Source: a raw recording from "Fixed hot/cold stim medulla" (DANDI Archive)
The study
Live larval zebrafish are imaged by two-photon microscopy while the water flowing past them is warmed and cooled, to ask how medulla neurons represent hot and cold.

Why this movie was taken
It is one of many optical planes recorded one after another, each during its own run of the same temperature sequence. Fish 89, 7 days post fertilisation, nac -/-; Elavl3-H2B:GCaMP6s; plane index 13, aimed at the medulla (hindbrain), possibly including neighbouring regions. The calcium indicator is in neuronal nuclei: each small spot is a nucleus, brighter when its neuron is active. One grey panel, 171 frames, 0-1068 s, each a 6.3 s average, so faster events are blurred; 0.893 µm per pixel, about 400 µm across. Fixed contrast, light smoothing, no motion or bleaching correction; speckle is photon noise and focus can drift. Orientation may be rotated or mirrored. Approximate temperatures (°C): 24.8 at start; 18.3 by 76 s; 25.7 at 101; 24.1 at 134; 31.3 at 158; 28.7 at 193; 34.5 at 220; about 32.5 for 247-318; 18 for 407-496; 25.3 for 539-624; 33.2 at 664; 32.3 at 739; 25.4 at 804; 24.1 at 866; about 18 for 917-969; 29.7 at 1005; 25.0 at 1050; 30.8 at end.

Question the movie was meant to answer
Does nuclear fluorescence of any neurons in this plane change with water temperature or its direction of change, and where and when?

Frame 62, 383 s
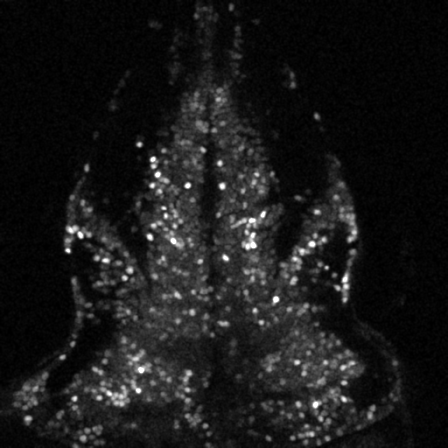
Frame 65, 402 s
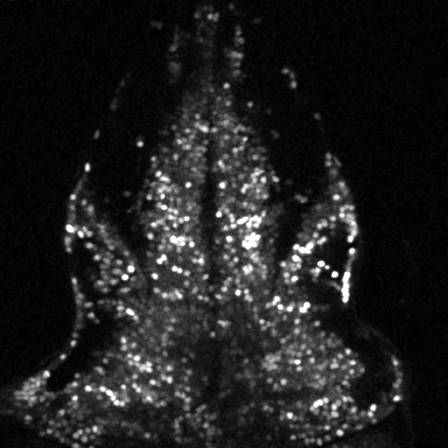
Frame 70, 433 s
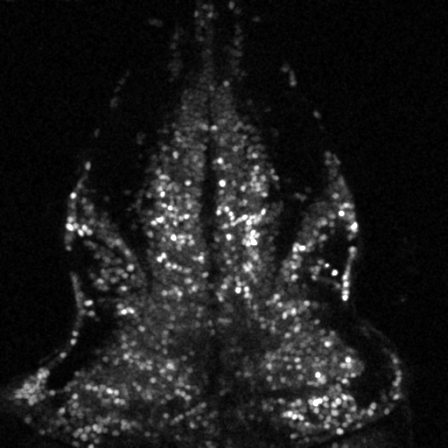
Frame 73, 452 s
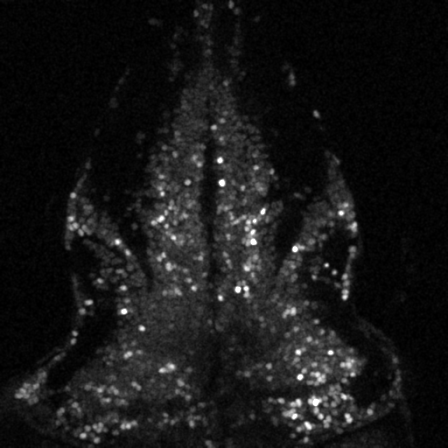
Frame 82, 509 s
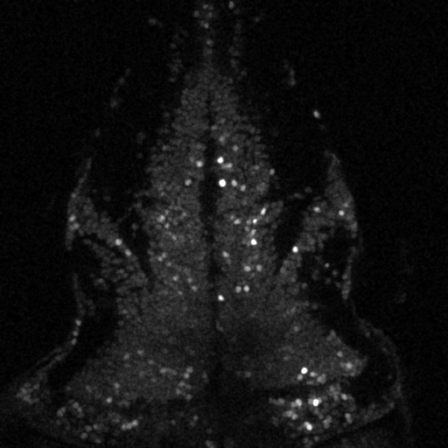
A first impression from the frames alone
One neuron appears to flash at the start of cooling from heat, twice, before the main cold response. On both heat plateaus this nucleus is faint (289-302 s, 729 s). It is much brighter just after cooling starts (333 s, about 15 s after onset; clear at 748 s and brightest at 760 s, after onset near 739 s). It is gone from that spot at 364 s and 792 s, while cooling continues. It was not evident at 25-57 s, during cooling from 25 °C. At 57-82 s and 364-402 s a different nucleus, about 20 µm more rostral, is bright instead. This could be a transient 'heat is ending' signal that hands over to cold cells. My notes described only populations and reported no such cell. Slow plane drift at 320-352 s and 773-792 s is the main rival explanation.

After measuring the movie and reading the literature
Hindbrain neurons active as water cools from heat
In three imaging planes from two larval zebrafish, a few per cent or fewer of the measured nuclei (51 of 2,154) became active during held heat, peaked as the water cooled through about 28-30 °C, and faded by about 25-27 °C on both coolings; whether temperature or movement drives them is not known.

Two limits come first. There is no tail record, so movement cannot be ruled out, and each run has only two long coolings from heat in fixed order, so the role of heat history cannot be tested.

The observation is real. One nucleus rises from about 50 on the first hot plateau to 138 at 346 s (28 °C) and is 21 by 364 s; on the second cooling it goes from 34 to 123 at 773 s and is 13 by 792 s, with noise of about 3. The neighbouring tissue keeps its texture as it disappears (0.81 and 0.89, against 0.1-0.3 when the plane is truly lost), so drift is not the cause. The 6.3 s averaging blurs timing but cannot make these events. The peaks reach the top of the display range, so their height is understated.

The wording needs changing. The cell is active before cooling starts, and crests about 30 s into it: a build-up, not a flash. It also fires at 547 and 597 s at a steady 25 °C. The hand-over to cold cells fails: on the second cooling it shuts off while this plane's 254 cold cells reach only 12% of maximum.

It is not alone. Cells chosen on the first cooling repeat on the second in 19 of 26 here, 21 of 38 in plane 4 of the same fish, and 11 of 19 in fish 85, against roughly 3% of unselected nuclei and 12-18% at false onsets. The largest false-onset counts, 15, 17 and 7, are not far below the real 19, 21 and 11. Planes 17 and 0 have 1 and 3 such cells; fish 73, with milder heat and a slower second cooling, has none of 19. A stricter onset score does not exceed chance in fish 85.

Most repeating cells are quiet in warming: 13/19, 21/21 and 11/11 in the first, 17/19, 17/21 and 11/11 in the second. Most ignore the brief coolings too, though focus in fish 85 is poor there. This fits a drive by held heat plus falling temperature, which is inference.

Behaviour is a serious rival in this plane: 14 of 19 repeaters, the target included, also have events at steady 25 °C. In plane 4 only 1 of 21 do, and in fish 85 4 of 11, so movement does not readily explain the whole set.

The nearest opened paper, PMC10310322, already describes slow-cooling, rate-of-heating, cold and mixed temperature-swim neurons in larval zebrafish. What may be new is the profile: held heat, a crest at 28-30 °C in cooling, and silence before the cold. It is best filed as a new case of known cooling or heat-offset coding.

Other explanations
1. Movement, swimming or arousal evoked by heat or its relief: about 0.4. For: the 597 s burst recruits 14.7% of nuclei with loss of image match, and 14 of 19 repeaters in this plane have an event in 545-622 s (28% of other nuclei have one above 8 SD, a different threshold). (86,213) correlates 0.88 with the target outside the ramps. Against: only 1 of 21 repeaters in plane 4 and 4 of 11 in fish 85 have such an event; frame-to-frame image jumps are not raised during the ramps (0.24 and 0.18 px, recording median 0.28) and correlate -0.28 with the set. Image jumps are a poor stand-in for tail movement, so this remains open.
2. Warm-tuned cells with adaptation or rebound: a version of the best explanation, not separable here. A fixed temperature band is disfavoured by silence of most repeaters in warming.
3. Focus drift: about 0.03. Neighbours stay in plane as the cell vanishes. Drift does hide the onset on the first plateau.
4. Temperature dependence of indicator brightness: below 0.02. Background hardly changes and the signal collapses with further cooling.
5. Chance coincidence for this single cell: small; for the set, about 0.05 given the moderate margin over false onsets.
6. Hand-over to cold cells: not supported. The set falls on ramp 2 while this plane's 254 cold cells reach only 0.12 of maximum (0.33 in plane 4, 0.26 in fish 85).

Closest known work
PMC10310322 (MINE, eLife 2023; opened) is nearest. Same: larval zebrafish, nuclear GCaMP6s, two-photon, temperature-receptive-field classes including slow cooling (cluster 4, enriched in forebrain), rate of heating (cluster 3, hindbrain), cold-excited (cluster 12), and mixed temperature-swim cells. Different: random laser heat and 10 s receptive fields. Left as possibly new: cells in hindbrain planes that are mostly quiet in warming, active on held heat, peak at 28-30 °C in cooling and stop at 25-27 °C; I saw none in the passages read. That paper's mixed temperature-swim class is also a fair match for the target, given its events at steady 25 °C. It cites Haesemeyer et al. 2018 and 2019 (rate-of-change and integrating neurons), not opened. PMC9831669 (mouse Kcnip2 dorsal horn; opened): cells that tune cold sensitivity; a different question. PMC10624821 (Drosophila ON responses) and PMC13171105 (mouse cold-selective lamina I): abstracts only; neither describes this profile there.

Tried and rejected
- Drift as the cause: rejected.
- Onset flash: rejected; gradual build-up.
- Hand-over to cold cells: rejected for ramp 2.
- A one-cell oddity: rejected; 16 of 885 nuclei (target included) correlate above 0.7 with it. That set was picked by likeness to the target, so its averages in a check are partly circular; the held-out counts in checks are the fairer test.
- Strict onset score (early minus the larger of plateau and late): 10 cells here (shift null mean 0.8, maximum 4), 13 in plane 4 (null mean 2.9, maximum 8; false onsets up to 9), but only 2 in fish 85 (null mean 1.2, maximum 5), which does not exceed chance.
- Image jumps as a movement proxy: no rise during the ramps, but insensitive.
- Cannot be run: tail movement, same cell in planes 12 or 14, varied ramp speed or heat duration.

